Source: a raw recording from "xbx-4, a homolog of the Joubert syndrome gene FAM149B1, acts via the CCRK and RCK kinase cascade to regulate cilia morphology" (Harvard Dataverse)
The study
The authors film GFP-tagged XBX-4 in sensory cilia of live worms, wild type or mutant for dyf-18 (DYF-18 is the worm's CCRK kinase), in amphid, AWA and phasmid neurons, to make kymographs and measure particle velocities.

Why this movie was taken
It is one of several wild-type recordings of phasmid cilia, in the tail. All deposited recordings are included, both those used for kymographs and those filed as not moving or discarded; which group this one belongs to is not stated. Grey is XBX-4::GFP, expressed from the xbx-4 promoter (promoter and tag order inferred from the file name). Dendrites and tissue autofluorescence may also appear; nothing is labelled in the frames. Single plane, 488 nm, so parts outside the focal plane are blurred or missing. 214 frames, 0.301 s apart, 0 to 64.1 s; full field 512 x 512 px, 0.133 µm per pixel. No stimulus is recorded; age, immobilisation and body orientation are unknown. Fixed contrast with gamma 0.5, so bright spots may clip; no bleach correction. The stack appears to have been motion-aligned, so shifting black borders and whole-image jumps or rotations can be artefacts.

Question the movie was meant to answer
Where is XBX-4::GFP in wild-type phasmid cilia, and does any of the signal move along them, and if so in which direction and how fast?

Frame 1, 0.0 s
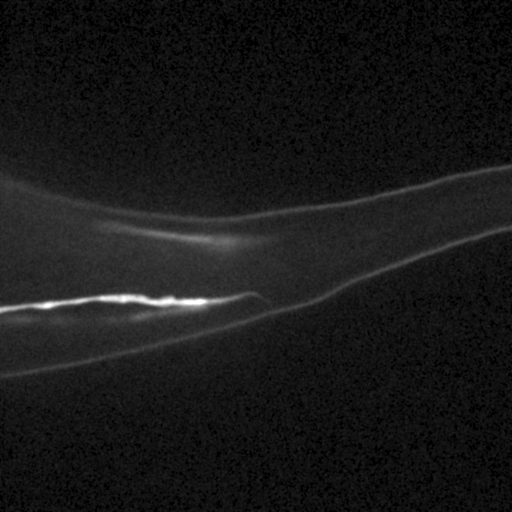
The phasmids are paired tail chemosensory organs. In each, PHA and PHB send dendrites toward the tail, and each dendrite ends in a cilium that passes through a glial channel to an opening in the cuticle. In other work on C. elegans cilia, kinesin-II and OSM-3 carry IFT trains toward the tip and dynein carries them back, typically at about 0.5 to 1.5 µm/s. XBX-4 is related to a Joubert syndrome protein and is studied here alongside the kinase DYF-18, which it regulates in sensory neurons (PMC9391949). The movie asks whether XBX-4 rides such trains or stays in place; at that speed, a particle would advance about 1 to 3 pixels per frame.

At the start, XBX-4::GFP is abundant along one sharply focused neuronal process, with uneven thickenings over roughly its last 14 µm. It then drops abruptly to a thin strand about 9 µm long along its curve, which hooks toward the cuticle. The process probably combines dendrite and ciliary regions, and the strand may be a cilium or its distal part, but without a base marker I cannot place the boundary. Overlapping PHA and PHB endings could also make the thick stretches. The fainter streak across the tail may be the opposite phasmid out of focus, or autofluorescence. A single frame cannot distinguish travelling cargo from fixed accumulations.

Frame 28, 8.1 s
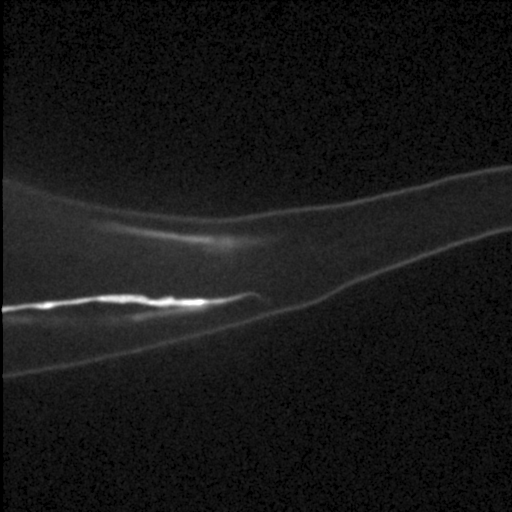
XBX-4::GFP is mostly held in stable pools, but a small moving fraction enters the thin strand and travels toward its tip. A faint pulse, some 5 to 10% above the local signal, starts at the strand's base about 3 s into the movie and is about 1.5 µm along it by 7 s, a speed near 0.3 µm/s. It is too weak to see by comparing two well-separated moments and emerges only when the strand is followed moment by moment. In phasmid cilia, kinesin-II has been measured climbing from about 0.1 to 0.35 µm/s as it crosses the transition zone (PMC11043347), so XBX-4 entering the cilium on a kinesin-driven train would fit both the place and the speed.

The isolated swelling and each of the more distal thickenings stay where they were. At typical IFT speeds they would have travelled about 4 to 12 µm, so these swellings are not themselves trains. They could be local widenings of the dendrite, membrane-rich regions near the ciliary base, or anchored XBX-4, with any exchange balanced. A fainter process converges on the distal thick stretch, which favours overlapping PHA and PHB endings there.

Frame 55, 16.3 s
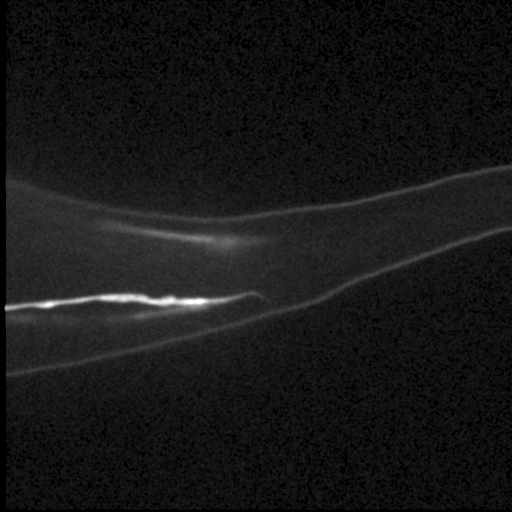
XBX-4::GFP sends a second, clearer pulse up the thin strand while the large pools stay put. The pulse leaves the end of the thick stretch at about 10.5 s and lies roughly 2 µm along the strand by 16.3 s, an average near 0.3 µm/s toward the tip. Nothing comparable returns toward the base. Cargo carried in by kinesin explains this best, since diffusion would spread a pulse rather than carry it steadily one way, and a focus change would brighten one place rather than a moving one.

The isolated swelling on the presumed dendrite and the more distal thickenings hold their spacing to within about a tenth of a micrometre, so over 16 s they have drifted by no more than about a hundredth of a µm/s. Anchoring, retention in wider membrane regions or balanced exchange would all look like this.

C. elegans sensory cilia are about 7 µm long (PMC9300729), so the strand's 9 µm or so, together with pulses starting at its base, suits a cilium, with the thick stretch mainly distal dendrite and periciliary base. Without a base marker that assignment is still an inference. If it is right, most XBX-4 waits just outside the cilium and a small part is carried in.

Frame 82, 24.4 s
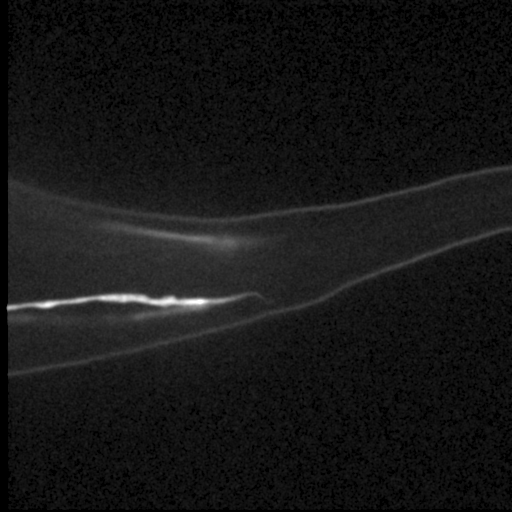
XBX-4::GFP in the moving pulse speeds up as it goes farther from the base. It covers the stretch from about 2 to 4.5 µm along the strand between 16.3 and 20 s, near 0.7 µm/s, after averaging about 0.3 µm/s over the first 2 µm. Beyond the strand's crest the signal is too weak to say whether it reaches the tip. In wild-type phasmid cilia, IFT trains speed up after leaving the transition zone, about 1 µm in, as slower kinesin-II hands over to faster OSM-3 (PMC11043347). The same acceleration here favours XBX-4 riding anterograde trains, and favours the strand being the cilium with its base where the thick stretch ends. The motors are not labelled, so the handover itself is inferred.

The isolated swelling and the thickenings nearer the cilium keep their places, and the strand stays much weaker than the stretch before it, so most XBX-4 is still retained or exchanging evenly.

The blurred streak on the other side of the tail ends in a thickening with a weak extension beyond it, at roughly the same level along the body. That resemblance makes the opposite phasmid more likely than autofluorescence.

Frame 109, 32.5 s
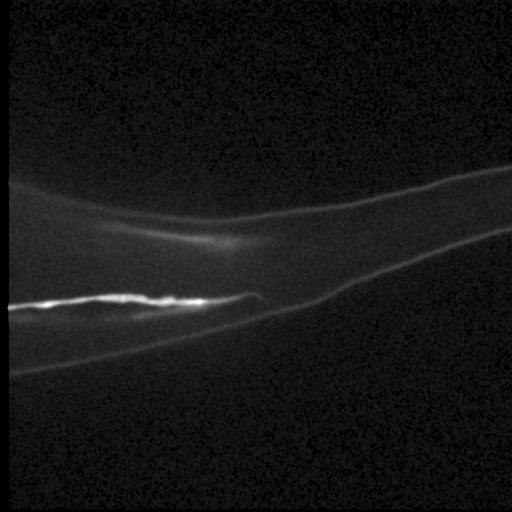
XBX-4::GFP stays in its stable pools, and no single pulse can be followed confidently up the strand in these 8 s. Faint fluctuations run both ways at about the level expected by chance, so transport is either sparser or dimmer now. The isolated swelling and the more distal thickenings keep their places along the phasmid neuron, now over 32 s. The hook keeps its length and brightness when neighbouring moments are taken together, so neither the cilium nor its XBX-4 content near the tip has visibly changed.

The pools are slowly dimming without shifting: by 32.5 s the thick stretch has lost about a fifth of its starting signal and the first part of the strand about a quarter, while the isolated swelling has lost under a tenth. The cuticle's autofluorescence fades as well, so bleaching probably explains much of this, with a slow focus drift possible.

The strand's signal also tapers, falling to about a sixth between its first and sixth micrometre. If the strand is the cilium, XBX-4 is sparser distally, although a narrowing axoneme, the second ending running alongside, or the hook leaving the focal plane could add to the gradient.

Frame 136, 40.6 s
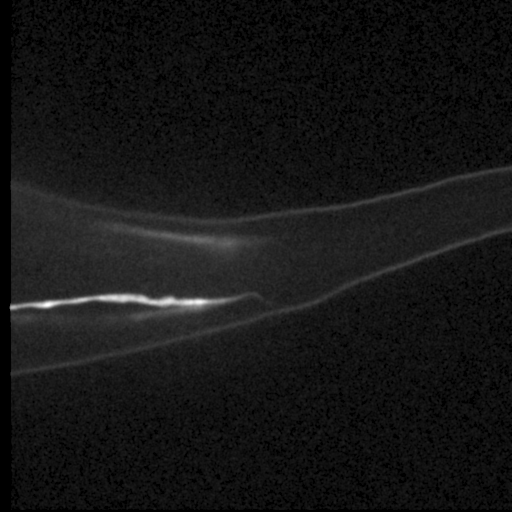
XBX-4::GFP again moves up the strand toward the tip. A faint pulse near 0.5 µm from the strand's base at about 37 s lies near 2 µm by 40.6 s, roughly 0.4 to 0.5 µm/s. It is less distinct than the one that entered at 10.5 s, but over these seconds tip-directed motion stands above chance, while base-directed motion does not. XBX-4 loading onto occasional trains would explain such scattered arrivals; other trains may carry too little to see.

The isolated swelling and the thickenings before the strand keep their spacing, now for more than 40 s. A persistent pool does not mean the same molecules stay in it, so retention and balanced exchange both remain possible.

The hook keeps its length, so there is no sign of ciliary shortening. The thick stretch looks slightly dimmer and less sharply bounded where it meets the strand. Because this step is small and focus is varying, with bleaching also under way, that edge is not good evidence that the pool is emptying into the presumed cilium.

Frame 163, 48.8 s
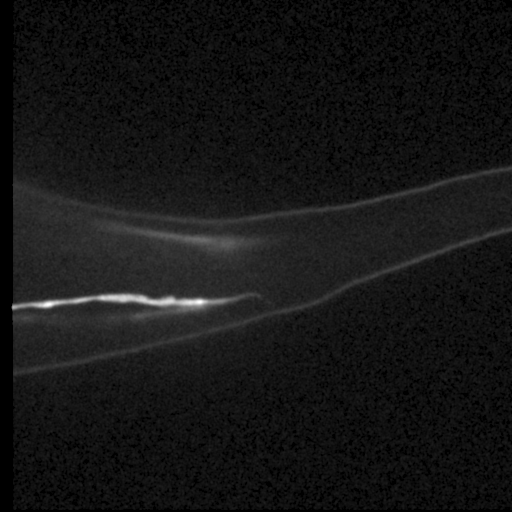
XBX-4::GFP continues to drift up the strand in faint pulses. The one near 2 µm at 40.6 s can be followed, with less certainty, to about 3.5 µm by 45 s, and tip-directed motion at about 0.4 to 0.7 µm/s remains above chance, with no matching return traffic. Dynein must bring trains back in a working cilium, so either XBX-4 leaves the train before the return trip, or it returns too thinly spread to see.

The pools keep their places, now for nearly 49 s. The thick stretch has regained a sharp edge where it meets the strand, but not its earlier brightness, which goes on declining slowly. Focus therefore explains the softer edge at 40.6 s better than XBX-4 leaving and refilling the presumed ciliary base. The first part of the strand has now lost about a third of its starting signal and the thick stretch about a quarter, against about a tenth in the isolated swelling.

The strand's hook looks slightly broken just past its crest, but the gap closes when neighbouring moments are taken together. It is not a separate particle, and retention or balanced exchange still fits the stable pools.

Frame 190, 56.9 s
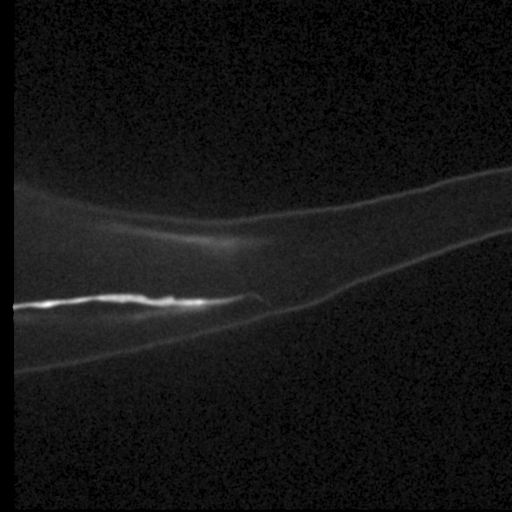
XBX-4::GFP still shows a weak tip-directed flow along the strand, at about 0.5 to 0.7 µm/s, although the individual pulses are now too faint to follow one by one. As the signal has faded, noise hides more of it, so fewer visible pulses need not mean fewer trains. The isolated swelling and the thickenings before the strand keep their places for almost 57 s, so retention or balanced exchange still fits the bulk of the protein.

The hook can again be traced in a single frame from its crest toward the cuticle. The strand as a whole is little more than half as bright as at the start, and its distal half has faded faster in these 8 s, leaving a step down about 5 µm from the base. If the strand is the cilium, XBX-4 could be richer in the middle segment, where C. elegans cilia typically have doublet microtubules, than in the distal singlet segment. The step was less sharp at 48.8 s, however, so tilt or focus could also produce it, on top of bleaching. The fainter converging process is dimmer too, continuing its gradual decline.

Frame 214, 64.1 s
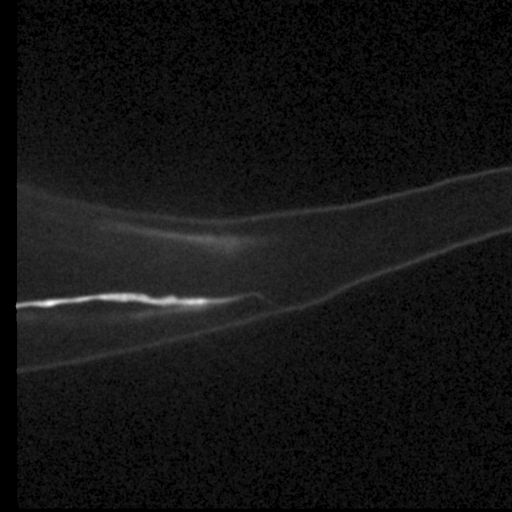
XBX-4::GFP ends the recording in the same pools it occupied at the start. The isolated swelling and the thickenings before the strand have held their places along the phasmid neuron for 64 s. Tip-directed motion in the strand is now barely above chance, probably because the signal has roughly halved there. The step at 56.9 s has softened again, and the hook can be followed almost to the cuticle, so that step was probably partly a focus effect, which weakens the idea of a middle-segment enrichment. The thick stretch has lost about a third of its starting signal and the isolated swelling about a seventh; bleaching and drift cannot be separated from real loss here.

Overall, this movie shows XBX-4 concentrated in the presumed distal dendrite and ciliary base, with a small fraction carried up the presumed cilium toward its tip. The clearest pulses moved at about 0.3 µm/s near the base, and the best of them reached about 0.7 µm/s farther out, which fits kinesin-driven IFT. No return movement stood out, though sparse or dim retrograde XBX-4 remains possible. Photobleaching recovery would separate anchored from exchanging pools, and a second colour on an IFT protein would show whether XBX-4 and trains move together.

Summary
The phasmids are tail chemosensory organs whose PHA and PHB dendrites end in cilia leading to an opening in the cuticle. In other C. elegans work, kinesin-II and OSM-3 carry IFT cargo toward the tip and dynein brings it back. Throughout this movie, most XBX-4::GFP is concentrated along the focused phasmid ending, with an isolated swelling and uneven thickenings over its last 14 µm or so. It then drops to a weak strand about 9 µm long that hooks toward the cuticle, probably the cilium. The pools keep their spacing from 0 to 64.1 s, so this XBX-4 is retained or exchanging without net displacement. A small fraction moves: faint pulses enter the strand at its base and travel toward the tip, most clearly in the first 20 s. All the signal fades slowly, the strand to about half and the thick stretch to about two thirds, probably largely by bleaching, with focus drift contributing. The hook keeps its length, so the cilium does not visibly shorten. A fainter converging process probably belongs to the second ending, and the blurred streak across the tail to the opposite phasmid.

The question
The movie answers most of it. Location: every frame from 0 to 64.1 s shows most XBX-4::GFP in the presumed distal dendrite and ciliary base, and less in the presumed cilium. Without a base marker, that boundary is inferred. Movement: yes, for a small fraction, and toward the tip. The clearest pulse left the strand's base at about 10.5 s, averaged about 0.3 µm/s over the first 2 µm, then about 0.7 µm/s to 4.5 µm by 20 s. An earlier one (about 3 to 7 s) moved at about 0.3 µm/s, and a weaker one (about 37 to 45 s) at about 0.4 µm/s. Tip-directed motion is above chance for most of the movie, ambiguous at about 24 to 32 s and marginal at the end. No base-directed motion stands out, although a few dim returning particles would be missed. No consistent transport shows along the brighter dendrite, where it would be hard to see.

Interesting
1. The moving XBX-4 accelerates along the strand. In phasmid cilia, kinesin-II crosses the transition zone at up to about 0.35 µm/s, and trains speed up beyond it as OSM-3 takes over (PMC11043347), so XBX-4 probably rides IFT trains. Confidence in tip-directed movement is high, in the acceleration moderate because it rests mainly on one pulse, in the motor handover low to moderate. Imaging with a tagged IFT protein, and in kinesin-II and OSM-3 mutants, would test it.

2. XBX-4 falls abruptly where the thick stretch meets the strand, and pulses start there. A gate at the ciliary base that lets XBX-4 through mainly on trains would fit, but a narrower process or overlapping PHA and PHB endings could also cause the drop. Confidence in the drop is high; in gating, low. A transition-zone marker, a volume or membrane reference and transition-zone mutants would test it.

3. The isolated swelling, about 21 µm before the strand, stays fixed for 64 s. It could be a dendritic varicosity or anchored XBX-4. Confidence is high that it persists, low on its cause. A cytosolic or membrane fill would separate the two, and photobleaching would show whether its molecules exchange.

